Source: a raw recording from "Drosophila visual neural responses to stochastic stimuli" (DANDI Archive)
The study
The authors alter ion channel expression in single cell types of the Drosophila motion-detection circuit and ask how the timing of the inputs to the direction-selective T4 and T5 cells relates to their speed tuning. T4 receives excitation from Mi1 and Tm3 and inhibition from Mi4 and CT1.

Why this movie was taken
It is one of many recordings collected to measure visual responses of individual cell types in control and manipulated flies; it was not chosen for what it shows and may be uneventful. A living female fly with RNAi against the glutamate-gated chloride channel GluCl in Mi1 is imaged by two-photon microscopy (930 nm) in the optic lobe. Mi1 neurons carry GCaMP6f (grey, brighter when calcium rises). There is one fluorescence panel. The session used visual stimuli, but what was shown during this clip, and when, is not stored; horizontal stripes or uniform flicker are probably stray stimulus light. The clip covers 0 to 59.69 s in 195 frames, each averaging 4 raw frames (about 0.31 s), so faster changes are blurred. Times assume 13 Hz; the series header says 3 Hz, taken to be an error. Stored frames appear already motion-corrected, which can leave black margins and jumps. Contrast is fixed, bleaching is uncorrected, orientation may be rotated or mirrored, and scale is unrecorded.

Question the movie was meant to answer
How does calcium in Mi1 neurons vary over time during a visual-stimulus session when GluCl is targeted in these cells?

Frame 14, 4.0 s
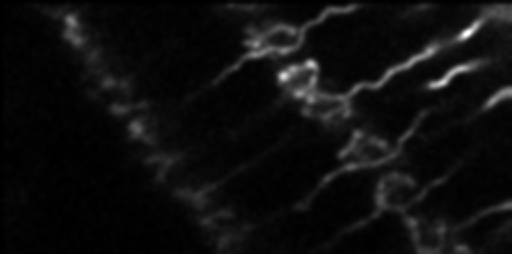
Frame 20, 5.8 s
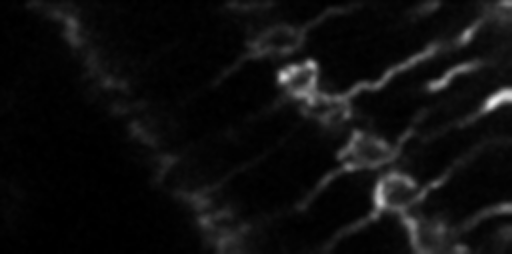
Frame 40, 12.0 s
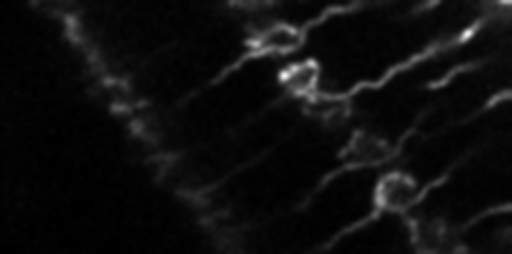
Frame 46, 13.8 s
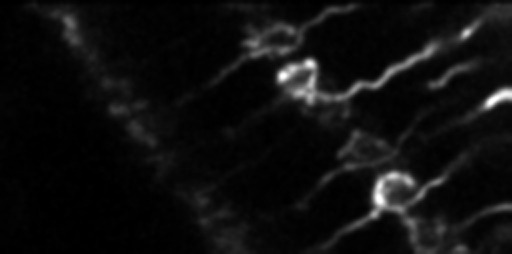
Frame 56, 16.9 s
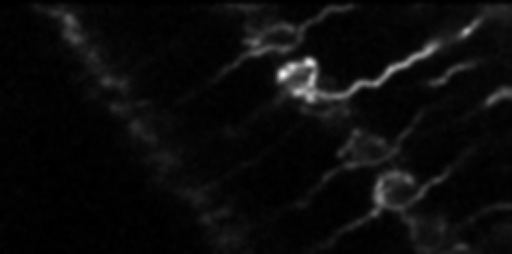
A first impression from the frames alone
Possible hidden rhythm of about 4 s, with the two cells about half a cycle apart. Seen in the frames and timed in the notes: the uppermost tuft has high points near 3.7, 7.4, 12.0, 16.0, 19.4 and 23.4 s. The C-shaped tuft is high or stepping up near 5.8, 9.8, 13.5, 17.8 and 21.8 s. Both series are spaced at about 4 s and are offset by about 2 s. The notes treated these as irregular, column-by-column events. A repeating local stimulus, such as a moving or alternating pattern crossing the columns in turn, would produce this and would give the missing stimulus clock (inference). A rocking focal plane would also make opposite ends of the row alternate: the uppermost cell dimmed as the C-shaped cell rose at 17.8 s, when the tissue softened. The C-shaped cell's small rebound at 7.4 s does not fit. The times were picked by eye, not from a spectrum.

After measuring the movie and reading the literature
Stray light reveals flashes driving opposite Mi1 responses
In one fly, during the first half minute, a faint light leaking into the picture switches on and off every four seconds, and about a third of the bright tissue follows it in two neighbouring zones, one brightest soon after the light comes on and the other after it goes off.

Two tests that would settle the cause could not be run: there is no stimulus log, and the cells' receptive fields are unknown. No control fly was available from the start of a session. What follows is one fly and seven light cycles.

Mi1 neurons are columnar cells that report light increments, one per point in visual space. The first reader suspected that two of them alternated every 4 s because of a repeating stimulus. The rhythm is there, and the evidence supports that cause.

The decisive signal was outside the cells. Cell-free pixels brighten by about 28 raw units in seven square pulses, 2 s long and 4 s apart, from 3.7 to 29.7 s. The step is near-uniform and sharp to about one frame, as leaking display light would be (inferred). The period is 52.0-52.3 raw frames, 4.00-4.02 s at 13 Hz but 17.4 s at 3 Hz; a round period favours 13 Hz without proving it.

With the pulses subtracted, 51 of 145 tissue tiles are locked to this clock: 27 peak around light-on, 24 after light-off, none between. A straight line across the field separates the two zones in 50 of 51 tiles. After the pulses stop, 2 of 145 tiles pass. The uppermost cell belongs to the early zone (0.13 s) and the C-shaped cell to the late one (2.46 s).

Several results limit this. Ninety-four tiles are not locked, nor are the triangular cell, cell4, one fragment and the lower deep layer as a whole. The late zone is the firmer: C, bot and frag2 fall at light-on in 7 of 7 cycles. The early zone rises at light-on in 5-7 of 7 but falls at light-off in only 4-5 of 7. The off-edge map repeats poorly between cycles (r=0.45). Single-region tests that ignore the clock are marginal.

Focus and registration do not follow the clock, and removing them leaves 96% of the rhythm. Four-frame averaging blurs latency but cannot create the lock.

Why the zones are opposite is open. PMC8967382, the nearest paper opened, describes a minority of opposite-sign responses in lamina neurons and attributes them to receptive fields off the screen; that fits a whole-screen flash. A pattern showing opposite contrasts to the two zones fits as well, and the late zone's size favours it slightly. A sign flip caused by the GluCl knockdown is unlikely: sign follows position, and Mi1 GluClalpha RNAi left mean ON responses unchanged.

Five other movies show no such clock, but all start later in their sessions. The source paper could not be read. The useful product is a stimulus clock for this clip; the biology is probably an ordinary retinotopic response. The next test is raw frames 1-400 of control sessions, with receptive fields mapped from the same recordings.

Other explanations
1. Rocking focus or motion: against - no clock lock of shifts or sharpness, regression leaves 96% of amplitude, and timing follows a light signal. <2%.
2. Stray light added to the tissue: against - lock remains after subtracting it, it is ~28 raw units against swings of hundreds to thousands, and the late zone has the opposite sign. <2%.
3. Chance or intrinsic rhythm: against - 51 of 145 tiles locked, 2 of 145 after the light stops. For - single-region tests without the clock are marginal. ~3%.
4. Pattern sweeping steadily across columns: against - 27 early, 24 late, 0 of 51 locked tiles between. For - ring3 (0.86 s) and the unlocked triangular cell (1.22 s) have intermediate phases. Not fully excluded; a minority of (b).
5. GluCl RNAi flipping the sign of some Mi1 cells: against - sign follows position (line separates 50 of 51 tiles), and published Mi1 GluClalpha RNAi left mean ON responses unchanged. ~5%. Needs receptive-field maps and a control fly at session start; neither could be run.

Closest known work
Nearest: PMC8967382 (opened by passage): with full-field stimuli 'a minority of ROIs responded in opposite polarity', attributed to receptive fields outside the screen (citing Fisher 2015, Freifeld 2013) and discarded. Same: opposite-sign responses within a cell type. Differs: lamina neurons L1-L3; no map of neighbouring columns in the passages read. Left as new: only an Mi1 example in which both signs form adjoining zones in one field, and the stimulus clock recovered from stray light.
PMC8371135 (opened by passage): 2 s full-field flashes in Tm9, few cells inverted, likely off-screen. Differs: Tm9, 4 s intervals.
PMC6845231 (opened by passage): Mi1 GluClalpha RNAi, full-field flashes, ON responses not different from control. Same kind of manipulation; averages only in passages read.
PMC13211874 (opened by passage): control Mi1 shows a transient rise at light onset decaying to a plateau. Like the early zone; no opposite columns in passages read.
PMC10256145 (opened by passage): Mi1 steps with surround suppression; no opposite columns in passages read.
PMC9474608 (source): not readable.

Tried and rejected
Plain autocorrelation and AR(1) tests alone: marginal, not relied on. Lower-left corner as clock: contaminated by a separate local glow in the first 6 s; whole-image brightness does not show the pulses. My first wording that the border repeats in the deep arbor layer is narrowed: deep tiles were locked early (8 or more of 27), deep_bot as a whole was not (R=0.40) and no deep tile was locked late. My first wording that both light edges give reliable maps is narrowed: the off-edge map alone repeats only at r=0.45. Second half of the movie as negative control: 2 of 145 tiles. The very bright first second was not interpreted.
Processing: averaging four raw frames blurs latencies below 0.3 s but cannot make a 4 s lock in 51 tiles; stored registration and the one-frame smoothing do not follow the clock; the excerpt limits the claim to the session's first minute. The high-pass filter used favours periods of this order, but the same filter gave no lock in the second half.

